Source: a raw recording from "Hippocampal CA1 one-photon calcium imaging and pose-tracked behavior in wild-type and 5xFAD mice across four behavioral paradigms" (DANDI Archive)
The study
The authors image dorsal hippocampal CA1 through a GRIN lens with a head-mounted miniscope in freely moving mice, in open fields and a contextual fear task, across days, genotypes and treatments (saline or the NMDA-receptor blocker MK-801).

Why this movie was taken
It is one of many recordings, not chosen for its content. Mouse F01 (5xFAD, an Alzheimer's model; male, 11 months) is on its first exposure to the fear-conditioning chamber, a week before any shock or injection. GCaMP6s (AAV, CAG promoter) brightens as calcium rises. Left: fluorescence, fixed contrast. Right: local dF/F above each pixel's 30th percentile, diffuse background removed, black 0 to white +23.4%; field-wide changes show only on the left. The clip is 0-59.43 s, starting 108 s into the session; 178 frames, each averaging 10 raw frames (about 0.33 s), so fast events are blurred. Pixels 2.5 µm; rigid motion correction; no bleaching correction. Scored freezing (1 s or more): 10.9-12.5, 18.5-19.9, 22.8-24.4, 26.1-27.7, 28.2-29.4, 30.0-31.1, 31.5-33.4, 54.5-56.0, 57.3-58.9 s. The body motion index (2 s means) is highest at 14-18, 34-38, 48-50 and 52-54 s.

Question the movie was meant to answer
Which CA1 cells are active, when and where, during chamber exploration, and is activity related to movement or freezing?

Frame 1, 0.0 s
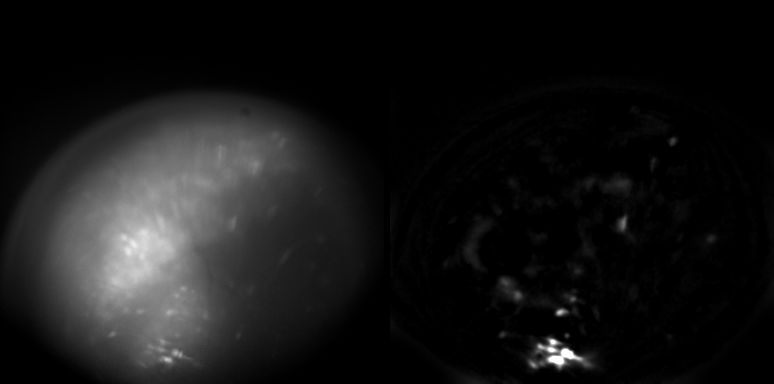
This is dorsal CA1 in a freely moving 5xFAD mouse, viewed through a GRIN lens. Its pyramidal neurons receive input from CA3 and entorhinal cortex, with local interneurons controlling when they fire. In other work, many fire sparsely at particular places, so exploring a new chamber should recruit changing subsets. Spikes open voltage-gated calcium channels, and GCaMP6s reports the calcium rise, lingering for a second or more after a burst. The CAG promoter is not neuron-specific, so interneurons or glia could also contribute. With no shock yet given, freezing here cannot reflect memory of a shock in this chamber; the test is whether activity follows movement or pauses.

At this moment the mouse is not scored as freezing, and activity is sparse and local. A tight group of at least five bodies at one edge of the field has calcium far above its own baseline, several saturating the dF/F scale, while a few isolated cells elsewhere are moderately raised and most of the tissue is quiet. The group may be neighbouring neurons firing together, though shared out-of-focus light could exaggerate their unity. The broad raw glow is probably neuropil and out-of-focus GCaMP, so it marks expression and optics more than firing; the dim half need not be silent.

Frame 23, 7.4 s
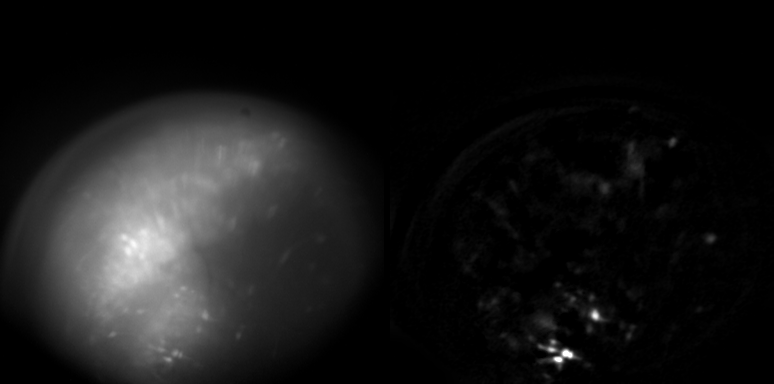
The active set in CA1 is turning over while one part of it stays high. Two or three bodies in the edge group keep calcium well above baseline throughout, longer than GCaMP6s usually takes to decay after one brief burst, so they are probably firing repeatedly. Their neighbours weaken by 3.7 s, partly recover around 5 s, then fade again. This uneven decline argues against the group being a single source blurred by scattered light.

An elongated mid-field cell fires a second burst here. Its calcium falls from 0 to 1.3 s, jumps within one frame at 2.0 s, then decays smoothly over about 1.5 s. A sharp onset with a slow tail is what a short burst of spikes should produce. The body just inward of the group falls quiet by 3.7 s, while another cell inward of the group, dark at 6.0 s, becomes strongly active by 7.4 s.

No freezing is scored here, so this turnover does not require a pause. Changing place or sensory input could drive it, but the mouse's position is unknown. Prolonged firing could also reflect hyperactivity reported in amyloid models, which this movie alone cannot test.

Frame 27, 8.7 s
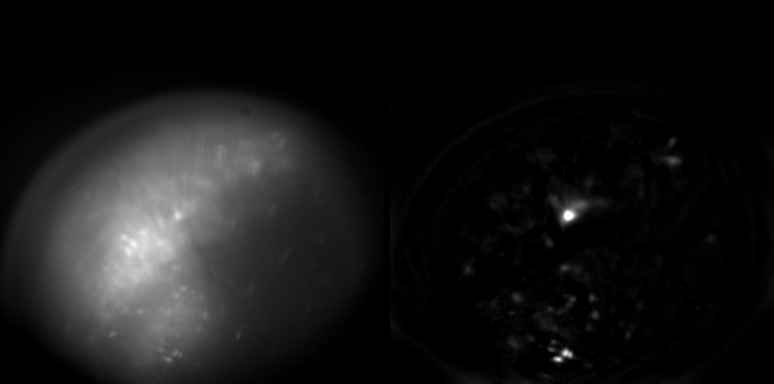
A single CA1 cell, quiet until now, has fired a strong burst. Lying along the border between the bright and dim tissue, it is dark at 8.1 s, at the top of the dF/F scale by 8.4 s and still larger at 8.7 s, where raw fluorescence stands about 30% above its surround. This steep rise probably reflects several closely spaced spikes, because GCaMP6s sums their calcium. A fainter fan appears with the body and strengthens along one arm. It may be calcium entering dendrites as spikes spread back into them, though neighbouring processes or scattered light could look similar.

Meanwhile, the inward cell near the edge group that was active at 7.4 s fades steadily over 1.3 s, as expected if its firing stopped and calcium was being cleared. Two bodies in the edge group stay high as their neighbours weaken. Activity is thus being handed between separate cells.

The new burst precedes the first scored freezing by over 2 s, so it did not need a freezing bout. It did not need movement either: the body motion index at 8-10 s is already about as low as in the freeze that follows, so the mouse was probably almost still.

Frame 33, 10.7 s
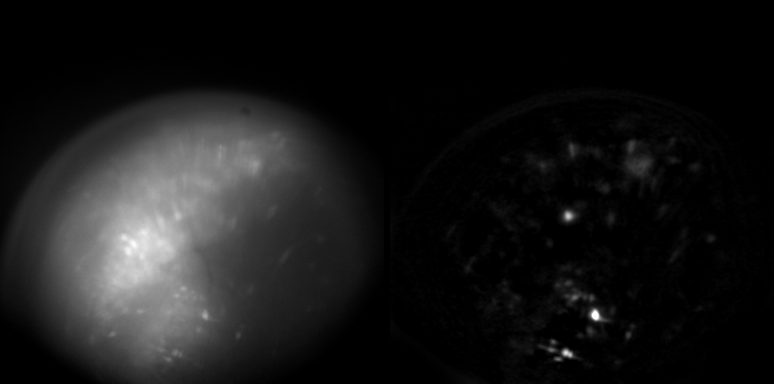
The border cell's burst is ending as an inward cell fires again. Calcium in the border cell falls smoothly but is still raised 2 s after 8.7 s, fitting GCaMP6s decay with little new firing. Its fan has nearly gone by 9.7 s. Dendrites can clear calcium faster because of their large surface relative to volume, but a weak signal would also sink into background sooner.

Just inward of the edge group, the cell that burst at 7.4 s had faded to a low plateau by 8.7 s. It climbs again from 9.7 s and saturates by 10.4 s, brightening in raw fluorescence too. The stepwise rise suggests several spikes spread over half a second or more, and a thin streak at one side may be a process. Side members of the edge group strengthen around 9.4-9.7 s, then weaken, so the group is re-engaged unevenly. Far away, a diffuse patch builds slowly, probably neuropil or deeper cells.

This second burst starts about 1 s before the first scored freeze at 10.9 s, with body motion already low. The same cell thus fired twice in 3 s, and one coincidence with slowing cannot show that stopping drove it.

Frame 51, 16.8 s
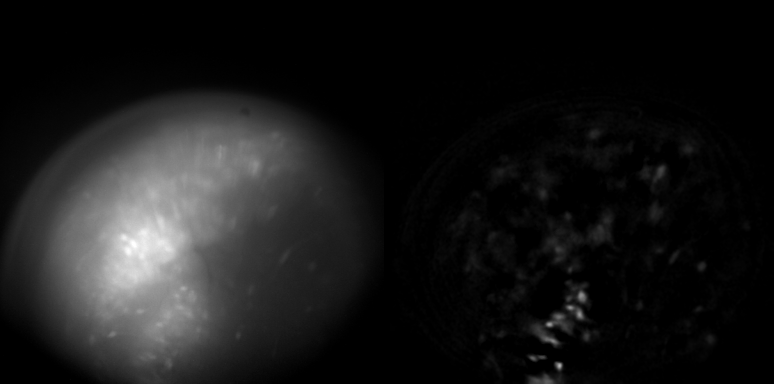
The strongest CA1 signal moves to new cells as the mouse goes from freezing to vigorous movement. Through the 10.9-12.5 s freeze, the saturated inward cell fades to about half as its calcium is cleared, then rises again at 12.8-13.1 s, just after the freeze ends. The distant diffuse patch strengthens to 12.8 s and then falls, so the pause neither silences CA1 nor excites it uniformly.

By 14.8 s, with body motion high, two bodies just inward of the edge group switch on near saturation. A third, farther inward, follows by 15.4-15.8 s, and by 16.8 s the signal is split among more, weaker bodies. Fixed bodies around this cluster stay sharp and move by less than about 0.5 µm, so separate cells firing in turn explains the shift better than tissue movement. Locomotion-linked input could be recruiting them.

Field-wide fluorescence also climbs about 5% by 16.8 s. This could be neuropil activity rising with movement, though blood flow or optics could contribute.

The border cell is still faintly raised at 15.8 s, 7 s after its peak. Its tail falls smoothly without new steps, so slow calcium clearance explains it better than further spikes.

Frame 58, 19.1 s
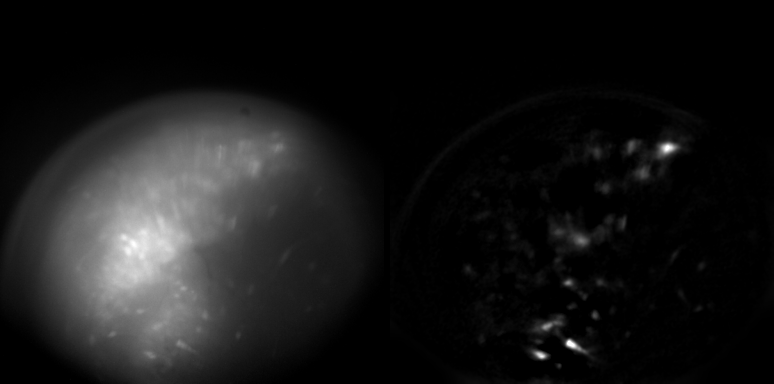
CA1 cells at opposite ends of the field switch on together as the mouse stops moving. Between 18.5 and 18.8 s, just after freezing is scored, a cell near the edge group and another at the far end of the bright tissue rise steeply, and both are stronger at 19.1 s and visible in raw fluorescence. The first extends a tapering streak, probably a proximal dendrite; the second brightens with dimmer neighbours. In other work, immobility favours sharp-wave ripples, which recruit scattered CA1 cells, but calcium at this speed cannot identify one.

Stopping is not required for firing: a different edge cell saturates by 17.5 s, stays high for about 1 s, then fades. The elongated mid-field cell, active in the first seconds, fires again at 17.8-18.1 s and decays by 19.1 s, and the inward cell also climbs before the freeze and falls within it. The inward cluster dims largely in place as movement ends, consistent with less locomotor drive, and field-wide fluorescence falls back by several percent. A diffuse mid-field patch persists beneath these bursts, and a new spot joins beside it at 19.1 s, probably deeper cells or neuropil.

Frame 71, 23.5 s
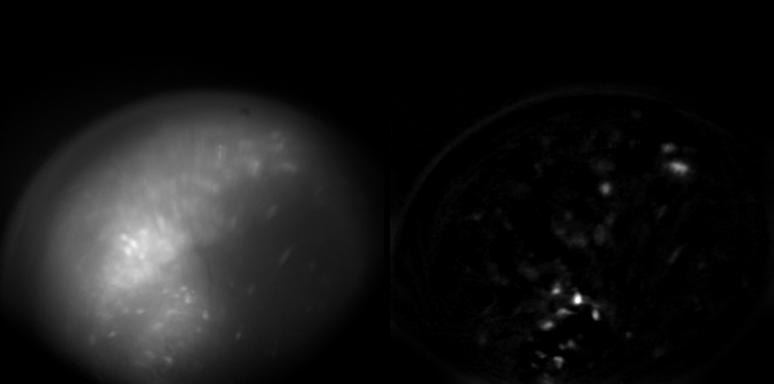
CA1 enters its next freeze with a largely different active set, so these two pauses do not re-engage one fixed group of cells. The streaked edge cell and the far-end cell stay high to 19.8 s, then fade over several seconds as calcium is cleared; neither rises again when freezing resumes at 22.8 s. Meanwhile another edge cell climbs from 20.5 s and peaks near 21.5 s.

The inward cell, which burst at 7.4 and 10.4 s, begins climbing again at 20.1 s, just after the previous freeze ends, and saturates by 22.2 s; it then falls through the new freeze. A round mid-field cell switches on at 22.2 s and decays too. During the freeze, a neighbour of the inward cell bursts by 23.2-23.5 s, and beside the fading far-end cell another strengthens from a faint start at 22.8 s. Firing therefore straddles the onset, fitting changing place or sensory input at least as well as a stop signal.

Several small bodies brighten together around 21.5-22.2 s, between freezes. Shared input is possible, but a slight focus shift could contribute. The diffuse patch peaks near 19.8 s and slowly fades, probably reflecting declining neuropil or deeper-cell activity.

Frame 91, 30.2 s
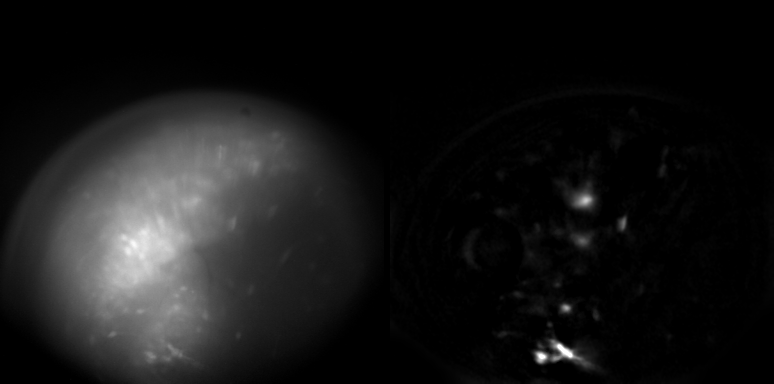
CA1 replaces most of its active set between pauses, then holds part of the new set through closely spaced freezes. The cell that burst at 23.5 s and the far-end pair fade by 26.9 s as calcium is cleared. During the 26.1-27.7 s freeze, an elongated edge cell with a tapering process, probably a proximal dendrite, becomes strongly active. It stays raised at 27.9 s, weakens by 29.2 s and saturates again at 30.2 s, so it probably fires repeatedly.

A mid-field cell with a diffuse halo is bright by 27.5 s and stronger by 30.2 s; the halo may be neuropil or scattered light. At 28.9-29.5 s the edge cell's neighbour and a cell farther inward peak, then weaken, keeping their own timing.

The elongated mid-field cell, seen at 0-3 and 18 s, keeps a different rhythm. It fires at 27.9-28.2 s and again at 29.5-29.9 s, each time in the brief gap after a freeze ends, and decays during the freeze that follows. Small movements between pauses might drive it, but two bursts are few.

Persistence of the edge cell could reflect immobility, or simply the mouse staying in one place: body motion stays low in the gaps too.

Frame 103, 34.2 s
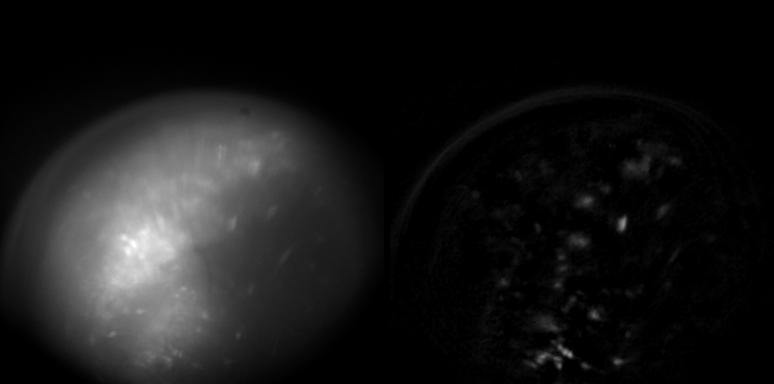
CA1 activity in the edge cell declines within a single freeze while other cells fire around it, so immobility alone did not sustain that cell. Raw fluorescence in it peaks at 30.6-30.9 s, then falls smoothly to 34.2 s, as expected when firing stops and calcium is cleared. Its dF/F looks saturated to 31.6 s only because the display clips; as it falls, separate neighbouring bodies become visible. Fixed bodies nearby stay sharp, so a focus shift is unlikely.

The elongated mid-field cell fires again. It has been fading to 30.9 s, rises at 31.2 s in the short gap between two freezes and saturates at 31.6 s, then decays smoothly through the freeze. A smaller rise at 33.9 s follows the end of that freeze. With the bursts at 28.2 and 29.9 s, this makes four in a row that begin as or just after a freeze ends. Two small mid-field cells switch on at 30.6 and 31.2 s, while the haloed cell slowly fades and a far-end cell flickers on at 32.2 s.

As movement resumes, field-wide fluorescence rises about 10% between 32.9 and 34.2 s. Many weak spots appear, but the lens rim also shows in dF/F, so tissue motion may explain some of them.

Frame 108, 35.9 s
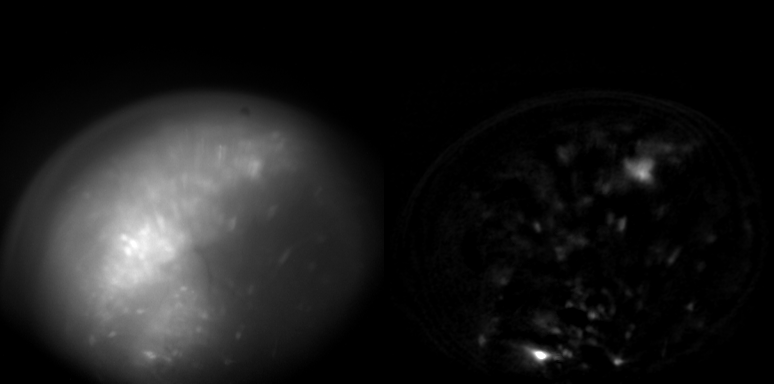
CA1 cells at opposite ends of the field fire in turn during vigorous movement, so strong activation here does not need a pause. At the far end, a diffuse glow strengthens by 34.9 s, gains a bright core by 35.3 s and then holds with little decay. Its irregular, lobed shape probably combines an active cell with neighbours, neuropil or deeper tissue. The lens-rim signal weakens as this patch rises, so whole-field motion is an unlikely sole cause. Field-wide fluorescence rises another 5% over the same seconds, which could be neuropil activity growing with movement, or optics.

An edge cell then brightens at 35.6 s and saturates by 35.9 s, visible in raw fluorescence too, with a tapering streak that is probably a proximal dendrite. This steep rise fits a burst of spikes. It lies where the edge cell of 17.5 s fired, also in strong movement, and about 60 µm from the elongated edge cell of 30.2 s, so it is not that one. A signal at almost the same place saturated at 29.2 s, within a freeze, so this cell or a close neighbour fires in both states.

The elongated mid-field cell keeps decaying, while a small mid-field cell peaks near 34.9 s and fades. Movement therefore does not raise CA1 cells uniformly.

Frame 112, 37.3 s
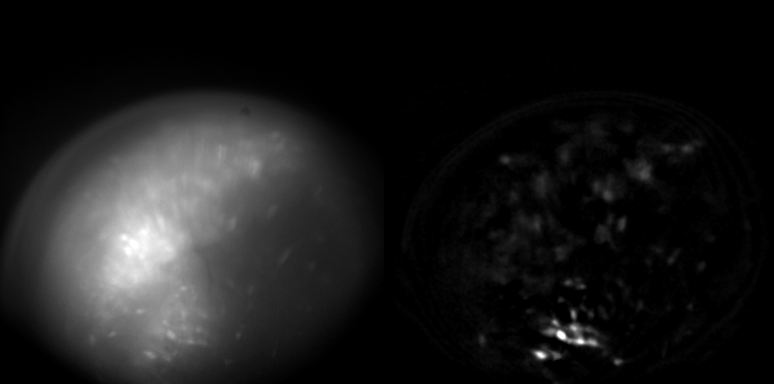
CA1's strongest signal moves from one edge cell into a chain of neighbouring bodies just inward of it, while the mouse is still moving vigorously. The edge cell stays high to about 36.3 s, then shrinks and loses its streak by 37.3 s, fitting calcium clearance after its burst. The inward bodies rise from faint at 36.3 s, brighten at 36.9 s and surge at 37.3 s, two or more near saturation. They start unevenly, so several neurons probably contribute, with processes or shared light joining them into a chain.

These are not the cells that lit up inward of the edge at 14.8 s, in an earlier spell of strong movement: the brightest bodies of the two groups lie about 40 µm apart and the two patterns do not overlap. Two bouts of vigorous movement thus engage different neighbouring neurons, which argues against a fixed movement-driven group and fits input that depends on place or on the action performed. Fixed bodies nearby lose some contrast at 37.3 s as the field brightens, so focus may add a little, but they do not move.

The far-end patch meanwhile fades from 36.3 s, its earlier hold ending without any pause in movement.

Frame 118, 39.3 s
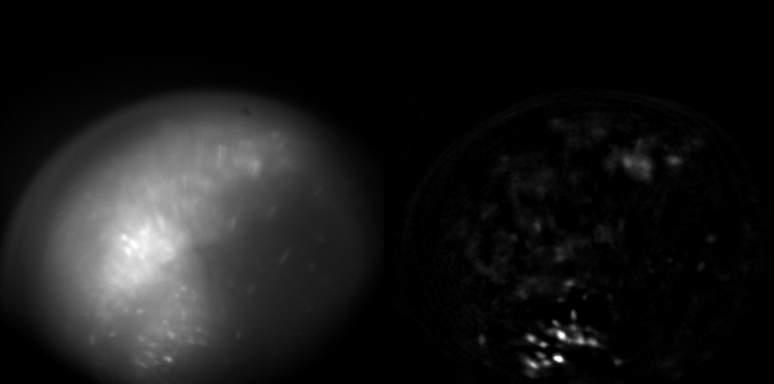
CA1's edge group is recruited again beside the inward chain, just as the spell of strongest movement ends. Between 37.6 and 37.9 s a faint edge body saturates while its bright neighbour weakens, and another cell between the group and the chain switches on. More edge bodies join by 38.6 s. Several small sources are distinct in raw fluorescence too, so this probably includes separate neurons firing. The abrupt joint onset, however, coincides with faint arcs around the brightest tissue, a sign of shifting tissue or focus that could add to it.

The chain dims unevenly: its outer bodies fade while one stays near saturation to 39.3 s. That cell probably keeps firing, so its activity outlasts the strongest movement without a scored freeze. This weakens a purely movement-timed explanation, although the tissue could have settled at a new focus.

The far-end patch strengthens again by 38.3 s, then partly fades, so its earlier decline was not the end of that activity.

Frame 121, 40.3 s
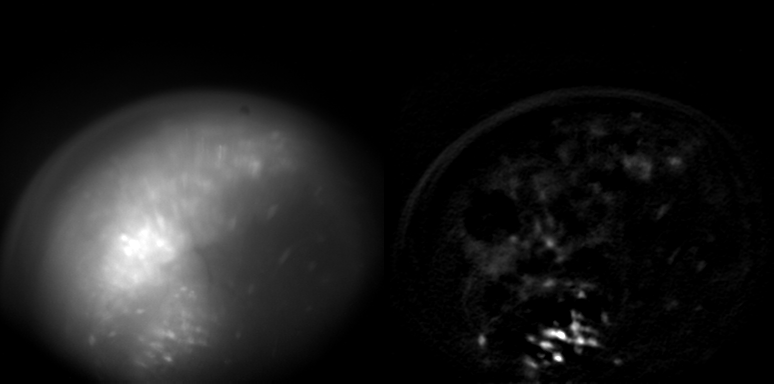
CA1's inward chain strengthens again without a scored freeze, but tissue motion probably makes the recruitment look larger than it is. The cell that stayed near saturation remains bright, and a neighbour pressed against it begins to rise at 39.6 s, then forms one elongated bright patch with it by 40.0 s. A body beside the chain follows, while the outer edge bodies weaken. The neighbour's early rise, before any strong lens-rim signal appears, favours some genuine new firing.

From 40.0 s the rim appears in dF/F and moves by up to about 5 µm relative to the tissue, the brightest tissue and fixed bodies elsewhere lose contrast, and a dark hollow opens there beside a diffuse glow. Such opposite changes fit a movement or focus shift better than sudden inhibition beside excitation. Most of the weak mid-field signal at 40.3 s is therefore poor evidence of new activity. One compact body within it is different: it goes from dark at 40.0 s to well above baseline at 40.3 s, with faint processes radiating from it, like a cell starting to fire.

The far-end patch holds to 39.6 s, then dims; calcium clearance is plausible, but the same shift could contribute.

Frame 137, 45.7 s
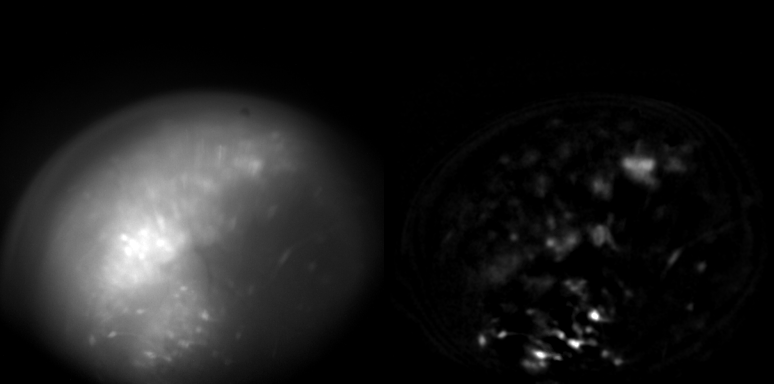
CA1's edge cluster stays active for over 5 s without a scored freeze, but different members carry the signal in turn. Its lower bodies lead at 41.3 s, another saturates by 44.7 s, and the inward cell, the one that burst repeatedly before 25 s, climbs from 44.0 s to saturation by 45.3 s, standing out in raw fluorescence. The separate timing argues for repeated firing by several neurons. The cluster also outlasts the lens-rim signal, and fixed bodies nearby have regained their contrast by 42.3 s, so a shifted focus is not what sustains it.

The compact mid-field cell saturates at 40.6 s, with short processes fanning from it, then decays smoothly to less than half by 44 s while the rim signal vanishes. That is the time course of a genuine burst, even though it began as the tissue moved.

A thin process beside a small body appears at 42.0 s and fades before the body does, perhaps a neurite clearing calcium faster. A ring-shaped border cell strengthens slowly; the indicator's usual exclusion from the nucleus could explain the ring, but slow firing, glial calcium or focus drift could explain the pace. At the far end, an outer cell peaks near 42.0 s before its inward neighbour takes over by 45.7 s.

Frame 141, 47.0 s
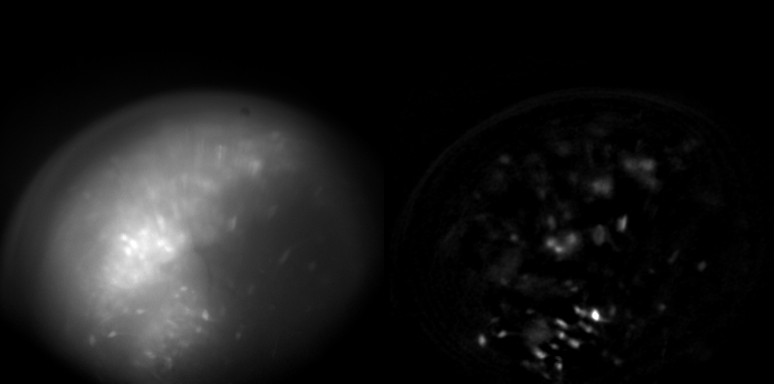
The elongated mid-field cell fires another brief burst beside the ring-shaped border cell, while the edge cluster's signal narrows toward its inward side. The slender cell, last active in the mid-30s, is dark at 45.7 s, clearly raised at 46.0 s, peaks around 46.3 s and then declines, as expected when closely spaced spikes stop and calcium is cleared. Several of its earlier bursts followed the end of a freeze; this one comes with the mouse moderately active and no pause before it, so the pause is not a requirement. The ring cell fades only slightly beside it, so the two have separate dynamics. The ring's slow time course still fits sustained firing, glial calcium or focus drift.

In the edge cluster, the inward cell remains saturated, probably from repeated firing, and a neighbour joins at 46.0 s. The lower bodies weaken as calcium is cleared, while a diffuse glow appears among them by 46.3 s, probably from deeper cells or neuropil. The far-end patch holds to 46.3 s, then dims, while one spot in the mid-field group strengthens. This turnover happens without scored freezing and before the next movement peak.

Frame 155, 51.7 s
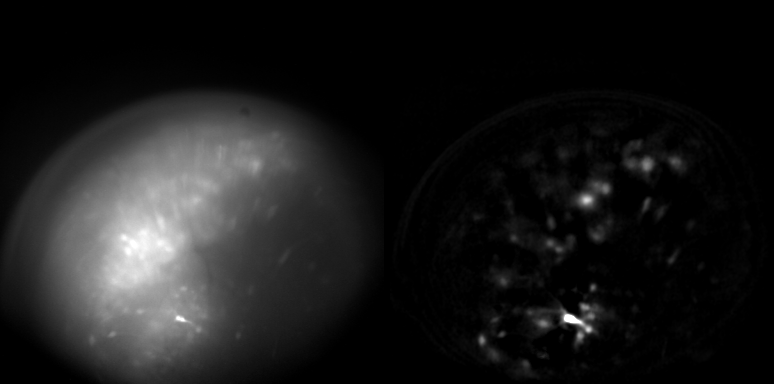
One CA1 cell in the edge cluster builds up the largest calcium signal so far, probably by firing repeated bursts. It stands out as a thin streak at 50.0 s and saturates the dF/F display by 50.4 s. Raw fluorescence shows two steps behind that clipping: about 30% above its surround at 50.4 s, a short plateau, then about 60% at 51.7 s, when it outshines its neighbours. Growth in steps over nearly 2 s fits continued spiking better than one brief burst. The apparent widening probably reflects signal above the display limit, not swelling. A thin line extending from the body is probably a dendrite, perhaps loaded by backpropagating spikes or a dendritic plateau potential.

The previously saturated inward cell weakens from 47.7 s, and other bodies are prominent there by 48.7 s. A slender cell in the dim half also jumps at 48.7 s and decays over 1-2 s, the course of a calcium burst, while fixed bodies around it stay equally sharp; the dim half is not silent. The haloed mid-field cell that was active at 27.5-31 s surges again between 50.7 and 51.0 s and holds. It and the edge cell strengthen between the movement peaks without scored freezing, so neither simply tracks peak motion or pausing.

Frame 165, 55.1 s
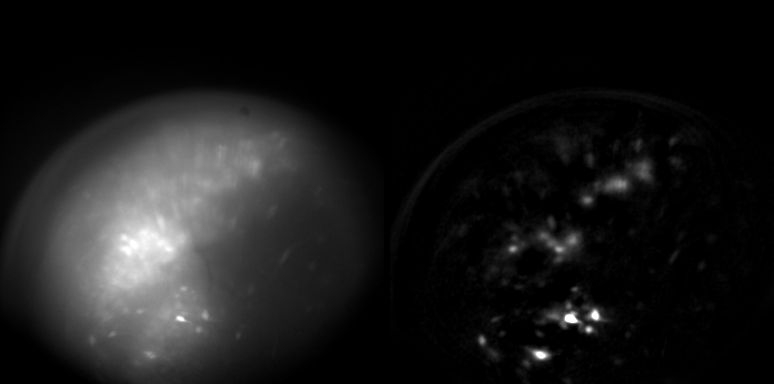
CA1 passes from vigorous movement into a freeze while several cells switch on, but they do not share one start time. In the edge cluster, the dominant cell looks saturated throughout, yet its raw fluorescence dips by 52.7 s and climbs again to about 70% above its surround at 53.7 s, so it probably fired a second strong burst during movement. Its long streak is gone by 52.4 s, as a lobe appears against it and raw fluorescence suggests two bodies, so a close neighbour contributes.

Inward of it, the inward cell strengthens from 53.1 s and saturates by 54.1 s, just before freezing is scored at 54.5 s. A far-end patch builds over the same second as the haloed cell beside it fades, probably through calcium clearance. A separate outer-edge cell switches on from 54.7 s and is strong by 55.1 s, when mid-field bodies have strengthened too. These later rises could accompany stopping, but the earlier ones cannot require a scored freeze. The lens rim and a mid-field hollow suggest that tissue motion adds to the weaker changes, less so to the compact bursts. Field-wide fluorescence begins to fall as the mouse stops.

